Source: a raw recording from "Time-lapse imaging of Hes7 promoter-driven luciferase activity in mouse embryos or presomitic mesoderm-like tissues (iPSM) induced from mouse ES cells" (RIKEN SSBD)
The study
Hes7 is a core gene of the mouse segmentation clock, which times somite formation from the presomitic mesoderm. The authors imaged a Hes7 reporter in presomitic-mesoderm-like colonies (iPSM) and E10.5 embryo explants, with or without the BET bromodomain inhibitor I-BET 151.

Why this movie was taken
It is the treated iPSM recording; the untreated one was made on a different day. One colony from E14TG2a mouse ES cells (2 days BMP4, then CHIR99021 + LDN193189) sits on fibronectin-coated glass in 1 mM luciferin. I-BET 151 (20 uM) was added at day 4 of differentiation, before the first frame. Left: bright-field. Right, same field: bioluminescence of destabilised luciferase under the Hes7 promoter (270 s exposure; brighter means more reporter activity). The circle is the edge of the field of view. 247 frames, 5 min 14 s apart, 0 to 21 h 27 min; frame 1 is the 121st acquired, about 10.5 h into imaging (inferred), and earlier frames are absent. Pixel size is uncertain. Contrast is fixed within this movie, so brightness cannot be compared with other movies. The authors report removing cosmic-ray spikes and background; luminescence gamma 0.8.

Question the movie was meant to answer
How does Hes7 reporter activity behave over time and across an iPSM colony under I-BET 151?

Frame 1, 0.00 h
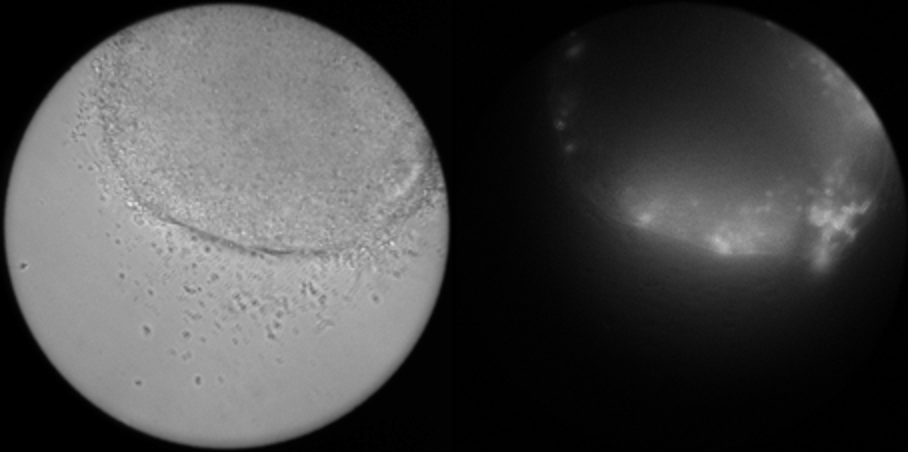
This colony of mouse ES-derived cells has been driven toward presomitic mesoderm, the tissue that makes somites. In mouse presomitic mesoderm, Hes7 protein represses its own promoter [PMC1402261]; delays in making the protein, plus rapid loss of protein and mRNA, turn this feedback into oscillations of roughly 2-3 h. FGF and Wnt signalling sustain Hes7 expression [PMC3541138], and Notch helps neighbouring cells keep in step, so activity can sweep through the tissue as waves. Destabilised luciferase decays quickly enough to follow promoter activity. I-BET 151 pulls BET proteins such as BRD4 off acetylated chromatin, so the test is whether transcription can still support these pulses and their coordination.

After about 10 h of imaging in the drug, the Hes7 promoter is still active, but unevenly. Reporter output is concentrated in a broad band inside the colony's lower margin, in an intense branched cluster beside it and along the far right flank, while the dense interior is dim and the left edge has only scattered bright spots. The margin probably holds the most PSM-like cells, though poorer oxygen or luciferin supply could also dim the centre. Small bodies scattered beyond the edge, either single cells or debris, give little signal. One frame cannot separate a pulse from steady expression.

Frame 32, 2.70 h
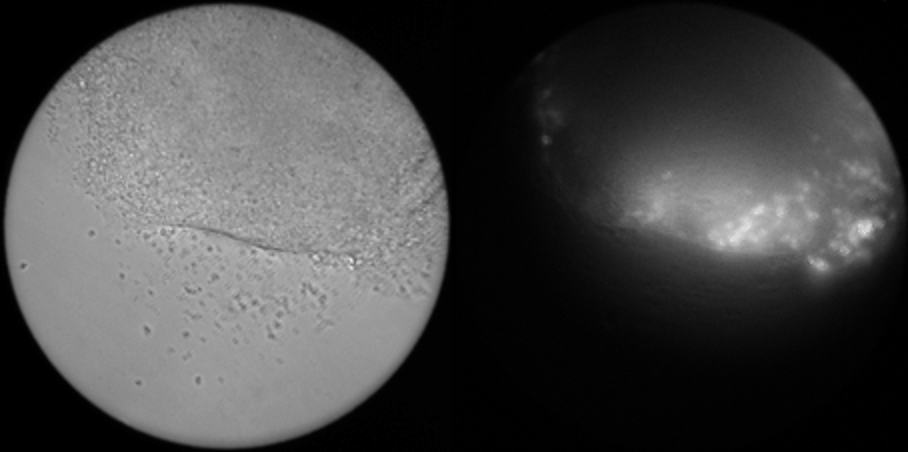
Hes7 promoter activity builds along the lower margin rather than completing a clear pulse. The band brightens from the first frame and faster after about 1.2 h, resolving into many bright spots, and its core has gained roughly 40% by 2.7 h with no intervening trough. The deeper tissue behind it gains about as much in proportion. Because the luciferase is short-lived, this probably reflects renewed transcription, so BET inhibition has not silenced the promoter. The rise alone takes about as long as much of a normal cycle: it could be the upstroke of a slow oscillation or a non-oscillating increase. The upper right flank dims meanwhile, so the colony does not act as one synchronous unit, but no travelling wave is clear.

The colony also spreads over the fibronectin on its left and lower-right sides, as migratory mesodermal cells can, while the fold on the right flattens. The branched cluster breaks into separate patches that shift outward, so some of its change is cell rearrangement. Thinning tissue could also sharpen spots or improve luciferin access.

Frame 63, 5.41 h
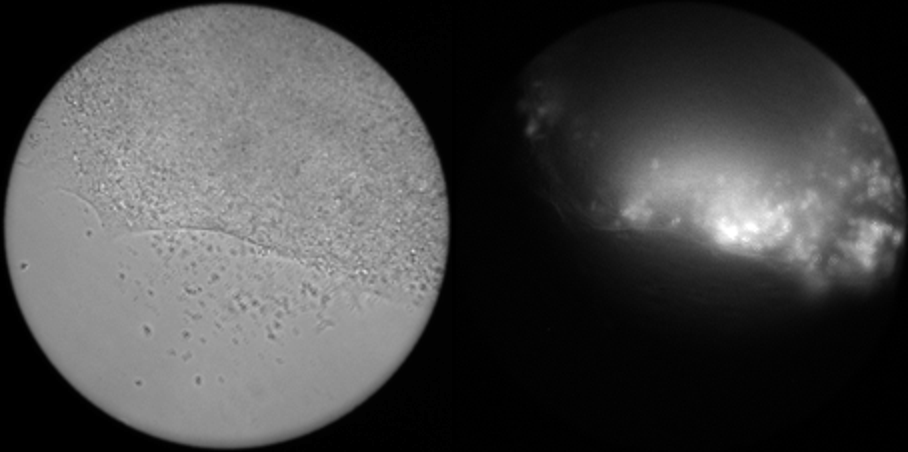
Hes7 promoter activity keeps climbing in the lower margin, and the climb now comes in steps. The core and the deeper tissue surge together until about 4.6-5.2 h and then pause, the first sign that separate parts of the colony change in time with each other. The core has not truly dipped since the recording began, so any shared rhythm is shallow and rides on a large slow rise. The left part of the band brightens until about 4.5 h and then fades near the edge. Activity thus differs locally, with no clear front sweeping across.

Other groups do dip: the right end of the marginal band loses about a tenth between 2.4 and 3.7 h before rising steeply, and the right cluster's spots weaken around 4.4 h and are stronger than before by 5.4 h. These are pulse candidates, but the cluster's patches are also moving and blurring. The colony keeps spreading: a thin, smooth-edged sheet advances on the left and cells push out at lower right, showing that they remain motile in I-BET 151.

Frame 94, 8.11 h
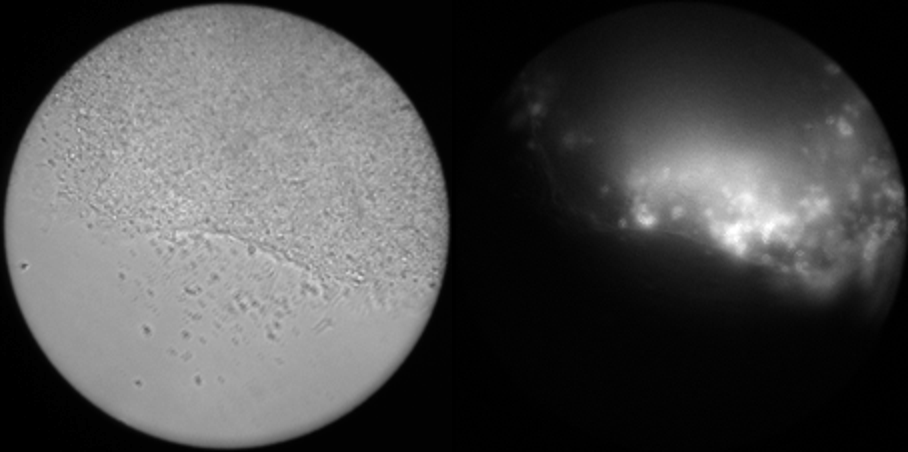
Hes7 activity stops climbing and begins to rise and fall gently at something like the clock's tempo. After a colony-wide pause near 5.8 h, the right half of the deeper tissue brightens to about 7.2 h and then stalls, some 2.6 h after its previous surge. The marginal hotspot peaks at about 5.9 h, loses about 7% by 6.6 h and regains its brightness by 8.0 h. These swings are small against a bright, steady background, so either each cell pulses weakly or many are out of step.

The hotspot meanwhile spreads into a wider, patchy band reaching into the colony, with dim gaps opening near the margin by 7.2-8.1 h. Neighbouring groups follow their own courses: the right cluster fades and disperses, a small patch at the left of the lower margin flares from about 6.8 h and peaks near 7.6 h, and a group on the upper right flank brightens from about 6 h. Weak coupling, cell movement and focus changes could each contribute.

Granular, cell-rich tissue now fills the left side behind the earlier thin sheet. Fine parallel streaks appear outside the central margin; they could be thin cells, matrix or a refraction effect. The small bodies scattered there have stayed in place for 8 h, so most are probably debris or dead cells rather than migrating ones.

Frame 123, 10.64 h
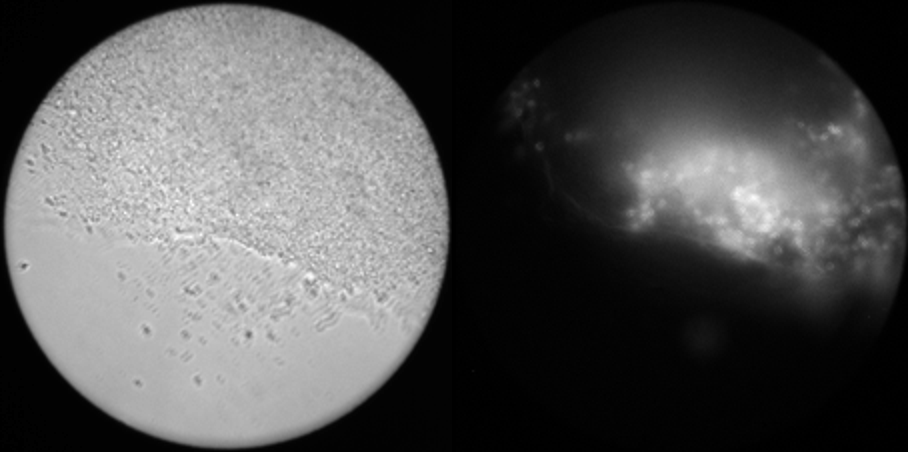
Hes7 promoter activity is now strongest deeper in the tissue, continuing an inward shift under way since the recording began. Here it comes mostly from the margin fading: the lower-margin core loses about 15% from its 7.4 h maximum, while cells further in add only a little and form a broad, mottled domain. The colony edge hardly retreats in this interval, so edge withdrawal does not explain it; an inward relay of promoter activity or movement of active cells could.

The right half of this deeper tissue peaks again at about 9.2 h and eases by 10.6 h, a shallow swing of about 4%. After the surges near 4.6 and 7.2 h this is a third maximum spaced by 2-2.6 h, so a weak clock may persist there in I-BET 151. The small left-margin patch that flared from 6.8 h fades by about 9 h, another rise and fall of roughly 2 h, though cells moving or leaving focus could mimic it. The upper right group stays active but rearranges.

A faint, blurred glow emerges beside the lower margin from about 9.5 h and moves outward to 10.6 h, when it coincides with a dark cell or clump in bright-field. It is probably a reporter-active cell crawling or drifting out of the colony. Its strong blur suggests that cells on the glass lie outside the luminescence focus, so weak expression there would be hard to see.

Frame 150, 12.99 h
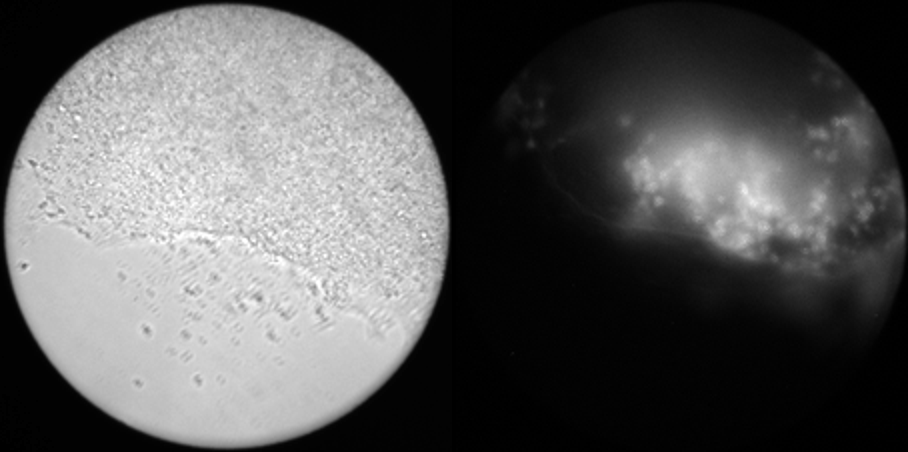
The deeper tissue completes another shallow Hes7 pulse. Its right half brightens to about 11.7 h, 2.5 h after its last maximum, and then loses about a tenth by 13 h; the left half rises and falls too, cresting about half an hour earlier. A region many cells wide dims as one, so cells there still share some timing, although most of the signal stays on throughout. The spacing matches the normal 2-3 h clock, while the depth is small, as expected if pulses are damped or only some cells take part.

Nearer the margin, neighbouring groups diverge. From about 11 h, reporter-active cells stand out around a dim pocket, which deepens until about 12.2 h. Bright-field shows no obvious hole there, so it probably contains low-Hes7 cells, though local thinning or focus could contribute. The left end of the domain dims at the edge while cells just inside remain active. The upper right group loses about a tenth between 11 and 12.2 h and does not regain it, so it gives no pulse here.

The glow outside the colony turns back toward the margin by about 11.3 h, and a fainter one reappears near the same cells at 12.3-12.7 h. The track out and back favours a motile reporter-active cell over debris floating away.

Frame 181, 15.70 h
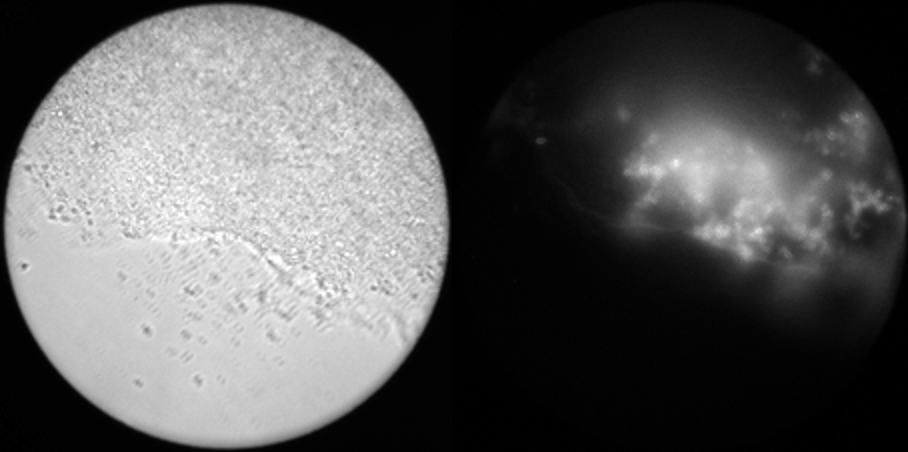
The Hes7 rhythm of the deeper tissue continues. Its right half reaches a trough near 13.3 h, brightens by about 9% to 14.5 h and is falling again by 15.7 h. The two bright lobes that stand out at 14.3-14.8 h, with a small focus in the left lobe peaking near 14.8 h, are part of this crest. The gap since the last maximum is 2.8 h, within or slightly beyond the normal range. The lobes crest within about half an hour of each other and no front crosses between them, so this looks like a locally shared pulse and not a clear wave.

Elsewhere timing is poor. The central hotspot near the margin fades after about 13.9 h on its own schedule. The upper right group dims around 14.6 h and brightens toward 15.7 h, but its cells rearrange and its summed signal mostly drifts down, so no rhythm can be read from it.

The marginal dim pocket stays dark until about 14.4 h and then becomes smaller and broken up by active spots, so cells probably moved in or raised expression there. The left-flank group fades to one compact active spot, while the colony outline changes little.

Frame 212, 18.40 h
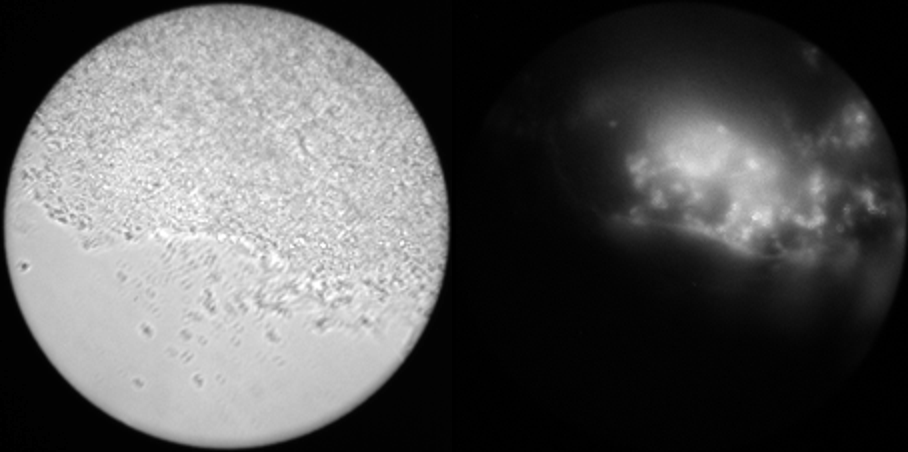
The deeper tissue pulses once more: Hes7 activity in its right half bottoms near 16.0 h, gains about 12% to a maximum near 17.3 h and falls again by 18.4 h, again 2.8 h after the previous maximum. This regular spacing makes a surviving, damped clock in that region more likely than chance drift. It remains a modulation of a strong steady signal and does not extend to the rest of the colony.

Toward the margin, the band becomes patchier: the cluster at the left of the domain fades after about 16.1 h, and a dim gap beside it, visible from about 17 h, is clear by 17.5-18.4 h. Further right, spots just inside the edge brighten from about 17.5 h. Active cells again outline a dim pocket near the margin, so its earlier filling was temporary. The upper right group concentrates into a bright focus at 16.6-17.1 h, then broadens and weakens toward 18.4 h. The left flank's last bright spot fades by about 16.9 h, and the residual glow there is gone by about 17.9 h.

Granular tissue extends across the lower-right margin, so cells remain motile. Their movement probably contributes to the changing mosaic outside the pulsing region.

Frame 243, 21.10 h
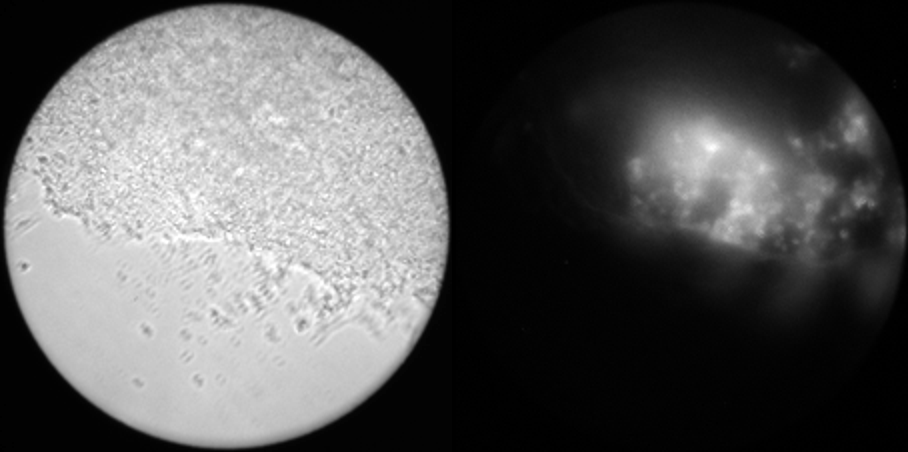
The deeper tissue runs through another Hes7 pulse, with a trough near 18.6 h, a maximum near 20.1 h about 9% higher, and a fall of some 7% by 21.1 h. This maximum again follows the last by 2.8 h. Across the recording this region has risen and fallen seven times, at intervals of 2.0-2.8 h, so transcription there still oscillates weakly in I-BET 151, while the left half and the margin show no consistent beat.

Other states differ in how long they last. A dim area between the deeper tissue and the marginal band persists from 18.4 to 21.1 h, longer than a normal cycle, so it probably holds cells staying low rather than passing through a brief trough. By contrast, a spot at the domain's left end brightens from 18.7 h, stays high at 19.4-20.1 h and fades by about 20.8 h, while a compact focus emerges in the deeper tissue from about 20.5 h. The upper right group dips near 18.5 h and brightens to about 19.5 h, an isolated pulse in a group without a steady rhythm.

Active cells encroach on the marginal dim pocket without filling it, and the lower-right tissue consolidates into a smoother-edged, spreading front. Faint glow there could be weak expression, scattered light or cells outside the luminescence focus.

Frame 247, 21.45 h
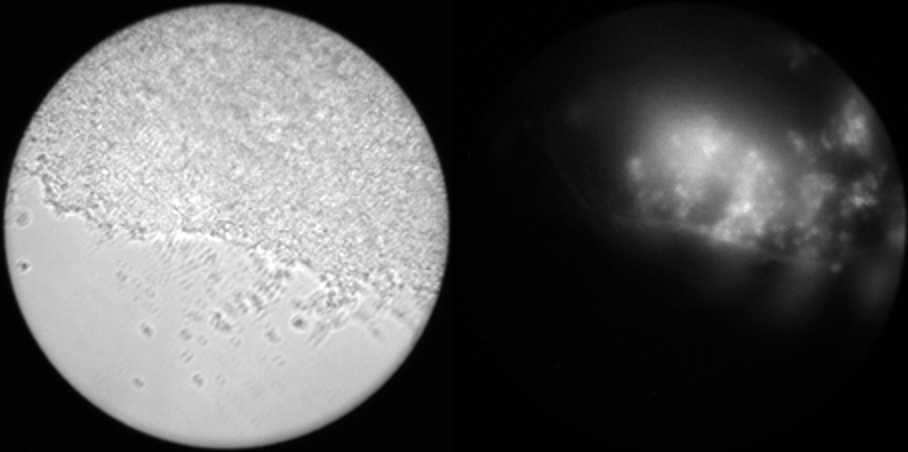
The deeper tissue is on the downstroke of its last Hes7 pulse. Its right half loses about another 5% in these 20 minutes, making about 11% since the maximum near 20.1 h, while the left half loses only about 2%. The compact focus in the deeper tissue softens as neighbouring spots stand out more, which fits falling promoter activity, though cell movement or a slight focus shift could do the same. The dim area between the deeper tissue and the marginal band persists, as expected if its cells are in a lasting low state. A small active spot appears at the lower-right edge in the last two frames, where the spreading tissue still rearranges, so at least one cell there probably expresses the reporter.

The recording thus ends with the main domain active but declining. In this I-BET 151-treated colony, Hes7 transcription continues as a shifting local mosaic, with a weak shared 2-3 h rhythm confined mainly to one part of the deeper tissue and no clear travelling wave. Single-cell cycles elsewhere remain possible but cannot be resolved in the overlapping light.

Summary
In mouse presomitic mesoderm, Hes7 protein represses its own promoter with a delay, giving roughly 2-3 h pulses that Notch helps neighbouring cells share. BET proteins support transcription, so I-BET 151 tests whether these pulses persist and stay coordinated.

In this treated colony, the promoter starts active mainly along the lower margin and right flank (0 h). The marginal core climbs from the first frame to a pause at about 5.2-5.8 h, and its last maximum comes near 8 h. Strong activity shifts inward throughout, fastest in the first 8 h. The right half of the deeper tissue then shows shallow pulses, with maxima near 7.2, 9.2, 11.7, 14.5, 17.3 and 20.1 h after a first surge near 4.6 h. From about 11 h, groups near the margin rise, fade and surround dim pockets on different schedules. The left-flank group's last bright spot fades by 16.9 h; the upper right group persists. Cells spread over the fibronectin, on the left mainly in the first 8 h and at lower right to the end. Total output peaks near 7.4 h and falls by nearly 30% by 21.45 h, through differentiation, luciferin loss or the drug.

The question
Largely answered for this colony. Under I-BET 151, Hes7 reporter activity persists for 21 h as a local mosaic on which a weak clock survives in one region. There the signal rises and falls about every 2.6 h, with swings of only about 4-12%, nearly in step across that region and without a clear travelling front. The left half of the deeper tissue and the upper right group show no consistent rhythm, and the margin at most a weak one. The course shows in the focused core (5.41 h), broad mottled domain (12.99 h), patchy margin (18.40 h) and fading but active end (21.45 h); the weak rhythm shows only in the brightness series.

The untreated colony, recorded on another day, pulses about every 2.5 h over most of its area, with swings of roughly 15-30% that remain strong 10-19 h into that recording. The treated colony is therefore weaker and less widely coordinated at a similar tempo. This suggests that I-BET 151 damps the shared oscillation more than it changes its period. One colony of each, a different day and the missing first 10.5 h leave that unproven, and steady scattered light also makes swings look shallower.

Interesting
1. A shared rhythm of about 2.6 h survives in the right half of the deeper tissue but not in its left half. Cells there may keep more FGF or Notch signalling; I-BET 151 has been reported to affect Notch signalling in cancer cells [PMC8443787]. I am fairly confident of the rhythm, unsure of the cause. Test by imaging sparse reporter cells in treated and untreated colonies, separating lower amplitude per cell from loss of synchrony.

2. Activity shifts inward from the start, first as deeper tissue nearly triples its output, then as the margin fades. Active cells may move inward, or interior cells may switch on later as local signals or supply change. The shift is clear, the cause is not. Test with nuclear-labelled cells tracked in three dimensions alongside the reporter.

3. A dim area between the deeper tissue and marginal band persists from 18.4 to 21.45 h, longer than a normal cycle, and the left flank goes dark although granular tissue remains. These cells may have left the PSM state or be held low by signalling; thinning or focus could contribute. Moderate confidence. Stain fixed colonies for Tbx6, Mesp2 and Hes7, with a constitutive luciferase control.

